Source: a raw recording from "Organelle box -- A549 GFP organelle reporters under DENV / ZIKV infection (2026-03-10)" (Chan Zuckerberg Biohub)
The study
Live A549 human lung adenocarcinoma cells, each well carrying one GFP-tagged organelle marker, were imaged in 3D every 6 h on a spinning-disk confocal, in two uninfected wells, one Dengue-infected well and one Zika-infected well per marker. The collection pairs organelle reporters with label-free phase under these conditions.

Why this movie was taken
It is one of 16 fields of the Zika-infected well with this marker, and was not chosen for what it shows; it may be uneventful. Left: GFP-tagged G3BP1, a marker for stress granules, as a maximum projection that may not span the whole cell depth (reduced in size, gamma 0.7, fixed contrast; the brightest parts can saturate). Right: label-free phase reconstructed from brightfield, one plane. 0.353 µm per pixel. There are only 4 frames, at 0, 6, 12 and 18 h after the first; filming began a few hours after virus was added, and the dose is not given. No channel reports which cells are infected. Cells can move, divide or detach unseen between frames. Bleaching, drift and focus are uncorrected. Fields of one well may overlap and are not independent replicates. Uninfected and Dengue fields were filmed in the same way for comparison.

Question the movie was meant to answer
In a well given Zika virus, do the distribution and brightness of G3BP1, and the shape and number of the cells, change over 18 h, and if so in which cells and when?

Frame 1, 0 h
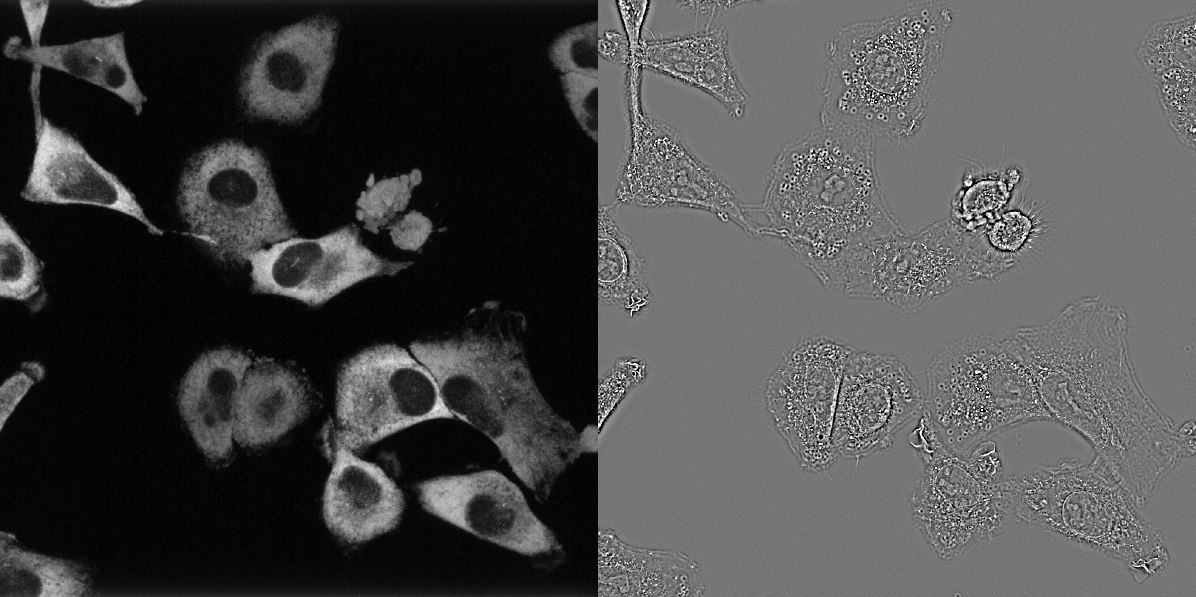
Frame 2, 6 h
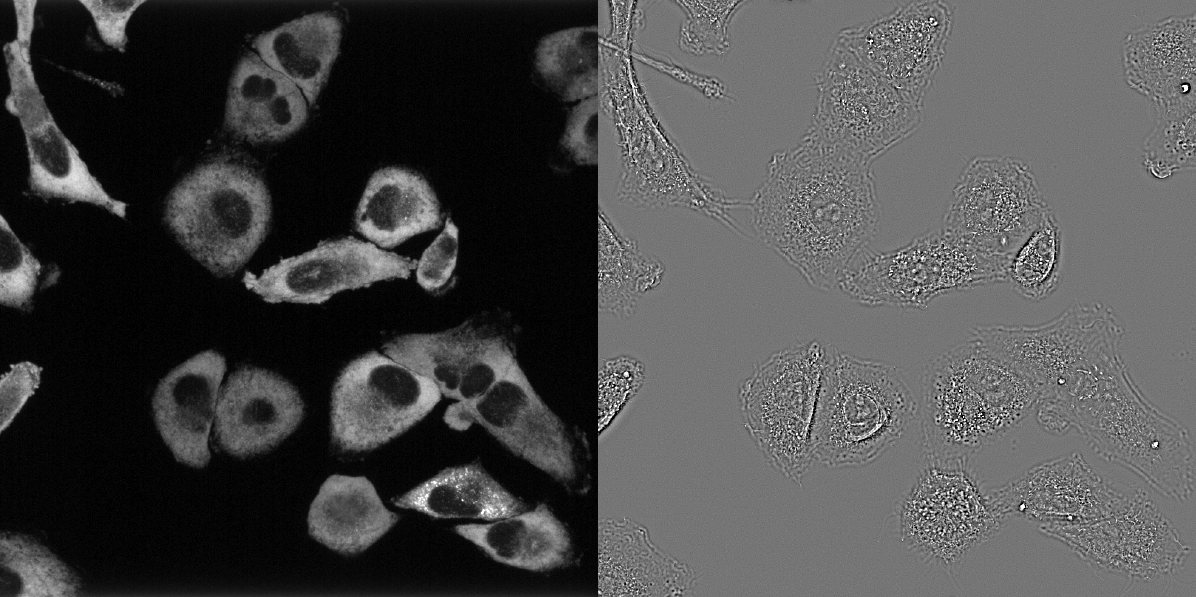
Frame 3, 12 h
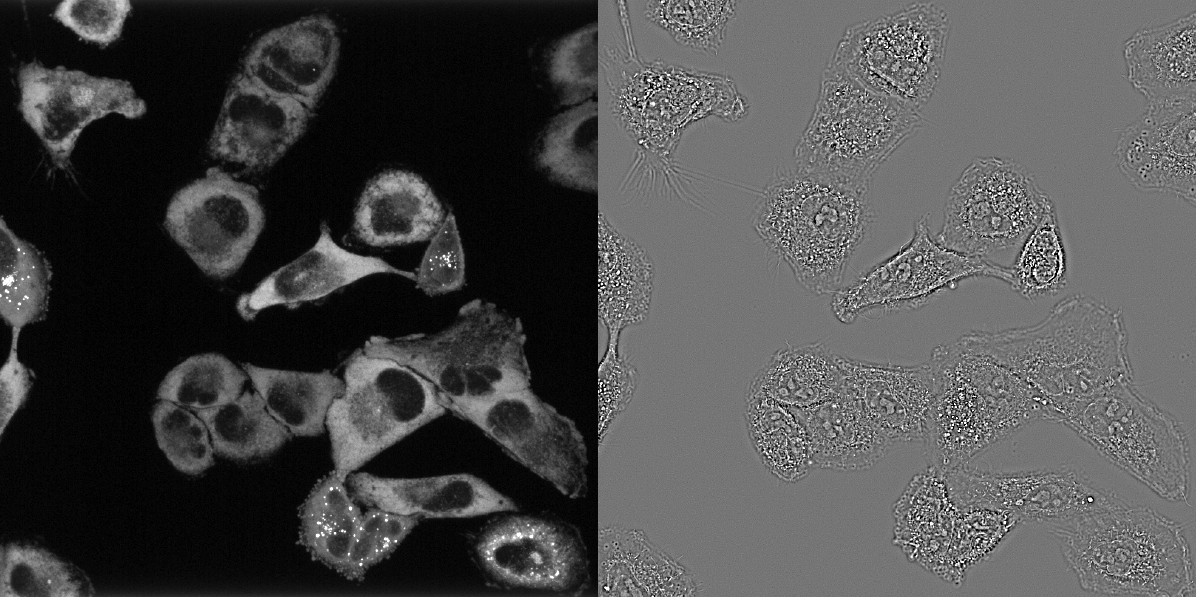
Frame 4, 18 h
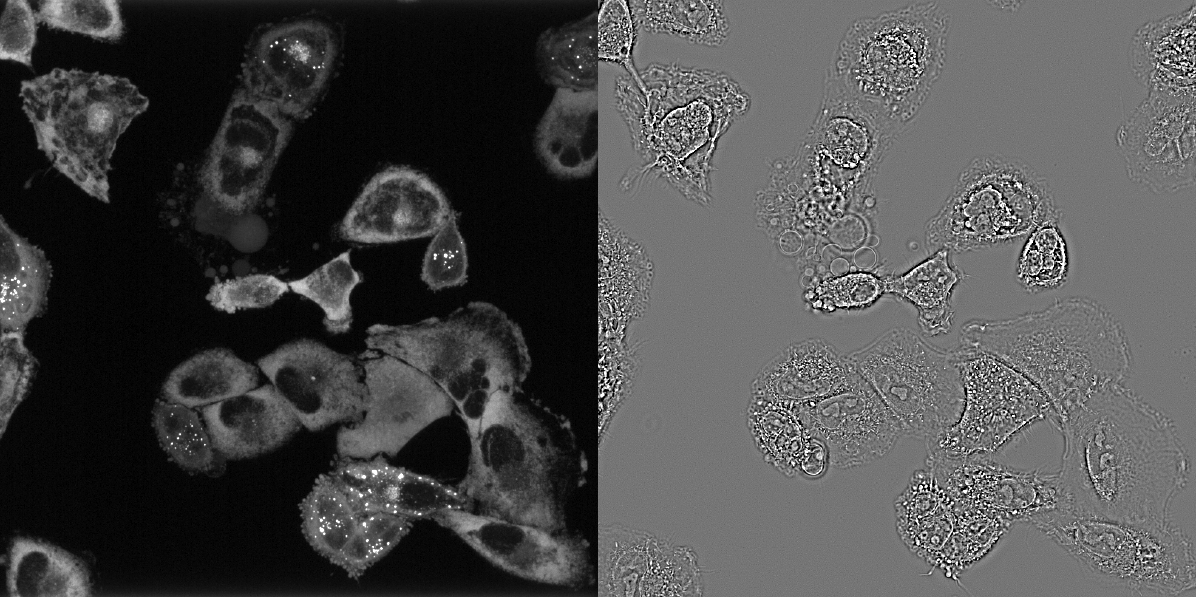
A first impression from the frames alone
The zone beside the nucleus gathers G3BP1 in a broad patch while the surrounding cytoplasm dims. Frames: a hazy patch far broader than a granule appears beside the nucleus, first clearly in the upper-left cell at 12 h, then in at least five cells at 18 h. At 0-12 h the same zone in other cells, such as the large central cell, is no brighter than the cytoplasm around it. According to the notes, four uninfected fields lack such patches. Known: flaviviruses remodel ER beside the nucleus and G3BP1 can co-localise with viral RNA. Inference: G3BP1 is drawn from the cytosol to replication sites. An aggresome-like deposit, or cell contraction thickening that zone, are rivals.

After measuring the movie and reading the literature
Stress-granule protein pools beside nucleus in Zika-well cells
In one well given Zika virus, some cells gathered a broad hazy pool of the stress-granule protein G3BP1 beside the nucleus late in filming; none of 15 and only one of 8 small zones checked in two uninfected wells came close, but which cells were infected, and what the pool is, were not tested.

The missing tests come first. Nothing in this movie marks virus, infected cells, ER or centrosome, and no unbiased detector confirmed the difference: two automatic finders gave similar hits in controls. What follows rests on windows placed by eye.

In uninfected A549 cells G3BP1 is slightly thinner beside the nucleus than around it: the medians were 0.77 and 0.83 of the surrounding 75th percentile in two wells, and 0 of 23 zones exceeded 1.5, though one reached 1.33. In the Zika well some cells reverse this. In the main movie 5 of 5 named zones were above 1.5 at 18 h, three smooth and two containing granules. Across three fields of that one well 11 of 18 picked zones exceeded 1.5, and three did not exceed the control maximum. One smooth cell and two granular zones appeared in a Dengue field. These are picked examples, not frequencies, from one Zika, one Dengue and two uninfected wells.

In four cells linked by eye from 12 to 18 h, the zone rose against the cell median in 4 of 4, but in absolute brightness in only 3 of 4. The surroundings dim too, yet so did all six usable spots in cells without a broad patch, and the patches gain less light than the rest loses. The first reader's patches are confirmed; the claim that G3BP1 is drawn from the cytosol to replication sites is not shown.

Could processing make it? The maximum projection can merge granules from several depths into haze, can overlay signal above the nucleus, and does not conserve total light; resizing blurs further. This could change patch smoothness, size and the light budget. It does not readily explain the contrast with uninfected fields treated identically. Median filtering was mine, but the patches are visible without it. Fine texture rose in infected fields and stayed flat in controls, which fits granules but means focus was not independently checked.

A perinuclear replication or assembly region is the leading explanation at about even odds. An aggresome in sick cells, or clustered granules, remain open. The nearest opened paper, PMC6613768, already shows G3BP1 with Zika dsRNA, envelope and replication complexes in fixed Huh7 cells; PMC10830107 found no enrichment in RNase L-deficient A549 cells. New here is only the before-and-after view in living A549 cells. A switch from exclusion to enrichment is suggested by 1 of 4 followed cells, with windows 6 um apart, and should be treated as a lead. Staining for dsRNA, NS3, ER and vimentin, a free-GFP control and denser imaging would decide.

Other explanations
1. Aggresome-like or pericentrosomal deposit in stressed or dying cells, about 25%. For: one round body in the likely centrosomal site; top-pair lower lies beside blebs, upper-left has ragged cytoplasm; very compact bright cases in ZIKV11 (279,150) and ZIKV13 (331,41). Against: the round cell keeps a smooth outline. Untested.
2. Stress granules or RNase L-dependent bodies clustered and merged by projection and resizing, about 18%. For: granules in two of five main-movie zones and two of three Dengue zones. Against: three main-movie zones look smooth; even their 10th percentile (0.333, 0.193, 0.269) exceeds the cell median (0.135, 0.086, 0.157). Not excluded at this resolution.
3. Contraction or thickness, about 4%. Against: mask areas of the four cells rose (7542 to 9417, 5331 to 5340, 4368 to 5066, 5786 to 6516 px; hand-drawn polygons), and control zones are typically dimmer than their surroundings.
4. Focus, display or projection, about 3%. See full report. No saturation in the patches.
5. Free-GFP or autofluorescence redistribution: untestable here, no free-GFP or untagged movie.

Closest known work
Nearest opened: PMC6613768. ZIKV in Huh7, fixed at 24 h: G3BP1 diffuse in mock, strongly colocalised with dsRNA, partly with NS5 and with E, and co-purified with replication complexes. Same: G3BP1 redistributes with Zika. Differs: fixed, antibody, one time, other cell line. Left as new: only before/after views of the same living A549 cells, plus one Dengue-well example.
PMC10830107 (opened): RNase L-KO A549, 24 h; G3BP1 not enriched in ZIKV/WNV replication organelles. Opposite result.
PMC5531678 (opened): TIAR gathers in perinuclear ZIKV RNA/NS1 foci in Vero; its discussion cites JEV capsid-Caprin-1 sequestering G3BP1 in the perinuclear region (primary paper not opened).
PMC10754076 (opened): live ER convergence to a perinuclear ZIKV replication compartment; matched passages do not treat G3BP1.
PMC12282152 (opened): an arterivirus; G3BP1 and dsRNA share perinuclear, later asymmetric regions.
PMC8857493 (opened): JEV with VCP inhibition; G3BP puncta overlap dsRNA.
PMC11962251 (review, opened): treats flaviviral recruitment of G3BP1 to replication sites as known.
PMC5533921 (Hou 2017, ZIKV and stress granule proteins): could not be opened, may show this.

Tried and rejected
Two automatic patch finders did not discriminate: they fired on rims, cytoplasm between nuclear lobes and granules, with similar hits in uninfected fields (for example, >1.2 at 18 h: 38, 67, 83 in Zika, 33 in Dengue, 58 and 20 in controls). So there is no unbiased count that supports the difference; the evidence is hand-picked windows. A first version returned nothing. Dimming as proof of recruitment was rejected. Three misplaced or mispaired comparison spots in a check were dropped. My earlier draft said transfer explains part of the dimming; withdrawn, since it is not shown.

